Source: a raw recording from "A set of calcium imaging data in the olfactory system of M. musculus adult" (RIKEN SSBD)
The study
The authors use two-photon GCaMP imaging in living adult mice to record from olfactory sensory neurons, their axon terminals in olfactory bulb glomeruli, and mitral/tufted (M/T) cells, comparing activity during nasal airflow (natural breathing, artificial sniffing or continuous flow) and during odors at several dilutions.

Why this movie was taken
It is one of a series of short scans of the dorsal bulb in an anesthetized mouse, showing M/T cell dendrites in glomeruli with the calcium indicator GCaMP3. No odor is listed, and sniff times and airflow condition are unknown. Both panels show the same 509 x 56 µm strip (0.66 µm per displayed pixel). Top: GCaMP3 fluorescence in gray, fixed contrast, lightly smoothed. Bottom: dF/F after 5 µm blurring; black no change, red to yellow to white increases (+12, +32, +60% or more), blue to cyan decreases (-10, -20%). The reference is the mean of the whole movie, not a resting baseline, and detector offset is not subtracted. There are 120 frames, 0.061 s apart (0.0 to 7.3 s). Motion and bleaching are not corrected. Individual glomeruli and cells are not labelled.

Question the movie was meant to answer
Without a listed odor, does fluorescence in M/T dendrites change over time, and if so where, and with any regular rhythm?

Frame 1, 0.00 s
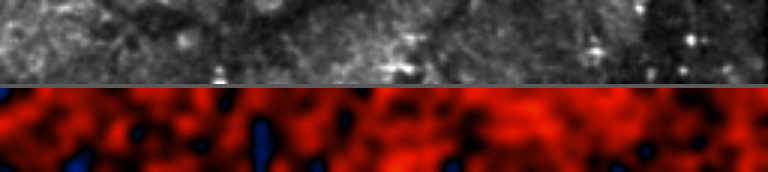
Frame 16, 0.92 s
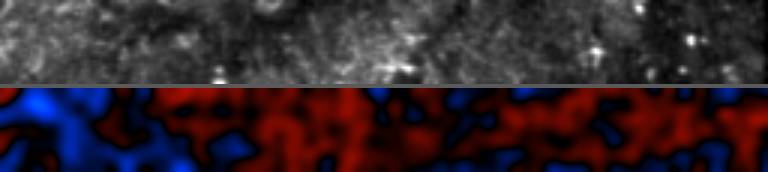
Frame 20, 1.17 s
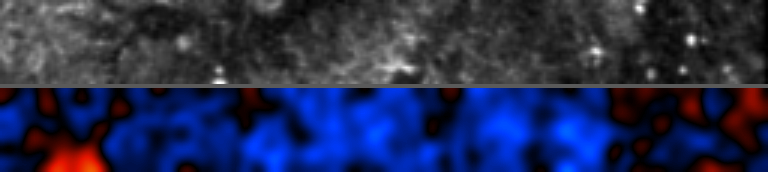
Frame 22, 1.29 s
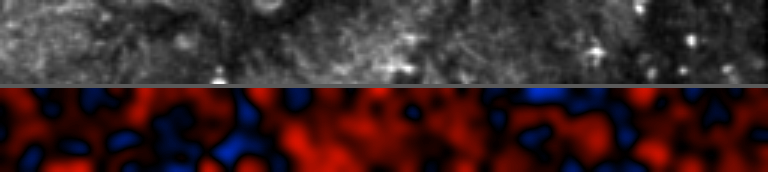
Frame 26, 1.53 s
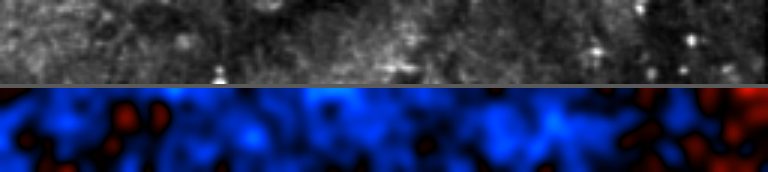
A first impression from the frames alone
The glomerular rhythm (about 2.9 Hz) and the tissue tremor (about 4.2 Hz) run at different rates, possibly because nasal airflow is uncoupled from breathing. Seen: highs of the centre from 0.25 to 7.18 s span 20 intervals of 0.31-0.37 s with no missed cycle. The notes' sideways tremor is near 4.2 Hz and leaves no trace in brightness. Established: in a freely breathing animal, breathing drives both nasal airflow and brain movement, so tissue movement would be expected at the glomerular rate. Inference: the study includes artificial sniffing. A machine-paced nasal flow near 2.9 Hz, with breathing or heartbeat (possibly aliased by the 16 Hz frame rate) moving the tissue at another rate, would explain both the two rates and the regularity. It would also strengthen a neural origin. Ordinary breathing at 2.9 Hz that moves tissue mainly in depth is the main alternative.

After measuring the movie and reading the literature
Glomeruli follow breathing; second tremor is probably heartbeat
In all four movies from anesthetized mice, smell-relay dendrites brighten about 2.7-2.9 times a second and the tissue shifts by under a tenth of a micrometre both at that same rate and at a second, faster rate, so the two rates give no reason to think air was pumped through the nose separately from breathing; ordinary breathing plus heartbeat is the likelier, but untested, cause.

What cannot be tested comes first: there is no breathing, heartbeat or airflow record and no z-stack, so causes below are inferred.

The first reader saw a glomerular brightness rhythm near 2.9 Hz and a tissue tremor near 4.2 Hz, and proposed that nasal airflow was uncoupled from breathing. Both rhythms are real. In file 19 the central territories cycle at 2.89 Hz with about 7% amplitude and 21 regular peaks; sideways displacement is strongest at 4.18 Hz. Brightness in file 19 has no trace at the tremor rate.

The premise fails, however. In 4 of 4 movies the tissue also moves sideways at the glomerular rate: 2.90, 2.83, 2.73 and 2.68 Hz against 2.89, 2.82, 2.75 and 2.68 Hz, by 0.06-0.08 um. Because changing brightness could fake movement, I tested this. Shuffling the edge template never reached the observed size in any of the four movies; surrogates with activity at 6 um and at 3 um scale but no added motion were exceeded in all four, narrowly in file 72. Movement is present where brightness changes under 1%. Against it, vertical movement at this rate is above its null only in file 86, and phase is inconsistent at the left of file 35.

Both rates differ between files and fall in file-number order, the tremor from 4.18 to 3.71 Hz. That excludes one fixed pump rate, not a pump with changed settings. The trend is weak evidence of a slowing animal: four points have a 1 in 24 chance of this order, recording order is assumed, and brightness frequency rises between halves within three of four files. The rates resemble published breathing (183/min) and heart (236/min) under ketamine/xylazine, but the anesthetic here is unstated.

I commit to spontaneous breathing for the glomerular rhythm and slower movement (about 80%) and heartbeat for the tremor (about 70%). Brightness is patchy, from 0.6% to 14% in one strip, so a mainly neural signal is likely, but a depth contribution is not excluded. The two-rate argument does not strengthen the neural case, since movement shares the rate.

Breathing-locked M/T calcium signals in anesthetized mice are published (PMC7378796). What is left is a technical measurement of tiny movements in four files. The likely source paper could not be read. A marginal brightness component at the tremor rate in 2 of 4 movies (72, 35) is more simply movement or blood volume than heartbeat-sensing neurons.

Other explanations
1. Paced nasal airflow uncoupled from breathing (first reader): about 12%. For: two rates, regular cycles. Against: tissue shares the glomerular rate in 4 of 4 movies, and that rate differs between files. Not excluded: a pump set to different rates whose pressure moves the tissue, with breathing at the second rate.
2. Brightness rhythm wholly from depth movement: about 7%. For: movement at that rate exists; a smaller depth share is not excluded. Against: amplitude is patchy, e.g. 14% and 0.6% in one strip (file 35), and the tremor, of similar in-plane size, goes with at most about 1% brightness.
3. Scanner jitter or mains as the tremor: about 8%. Its frequency differs between files and it is in both axes; but it is uneven across the strip (file 19: R2 0.50 at the right, 0.06-0.10 elsewhere).
4. Movement at the brightness rate is registration bias from activity: about 4%. Against: shuffle, surrogates and weakly modulated windows. For: one axis only; narrow margin in file 72.
5. Aliasing: under 5% for brightness, about 15% for the tremor (row phase).

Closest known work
Nearest opened: PMC7378796 (passages read): breathing-locked calcium signals in mitral and tufted cells and OSN terminals of anesthetized mice. Same: sniff-locked baseline signal. Differs: GCaMP6f cells, measured sniffs, motion corrected. Left as new here: only the measured sub-0.1 um movement at two rates in these files, a technical detail.
PMC8222234 (passages read): heart 236/min, breathing 183/min in mice under ketamine/xylazine. Similar rates; no bulb imaging.
PMC12506969 (passages read): describes Iwata 2017 and airflow sensing in the bulb.
PMC11491361 (opened): commentary on Jammal Salameh 2024, heartbeat pressure pulses modulating bulb neurons; electrical recordings.
PMC3543396 (abstract opening only): cardiac and respiratory movement artifacts in two-photon imaging of living mice; rates not checked.
PMC3027679 (abstract opening only): nasal airflow uncoupled from breathing in anesthetized rats, the condition the first reader proposed.

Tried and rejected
The first registration script failed on a library argument. Integer-shift correlation with parabola gave smaller displacements and had no brightness control, so it was replaced by a gradient fit with local-gain nuisance. Mains: from 16.3 Hz, 50 or 60 Hz folds to about 1.1 or 5.2 Hz, not 4.2 Hz. Template contrast as a defocus measure followed brightness in phase, so it gave no independent depth test. Processing: the display is lightly smoothed, 8-bit, gamma 0.8 and 2 um per native pixel; these weaken absolute displacement values but create no rhythm. The mean-of-movie dF/F reference and 5 um blur do not matter for rates: the gray panel gives the same frequencies. No projection or averaging over time is involved. All 120 frames were used; 7.3 s limits the trend evidence.

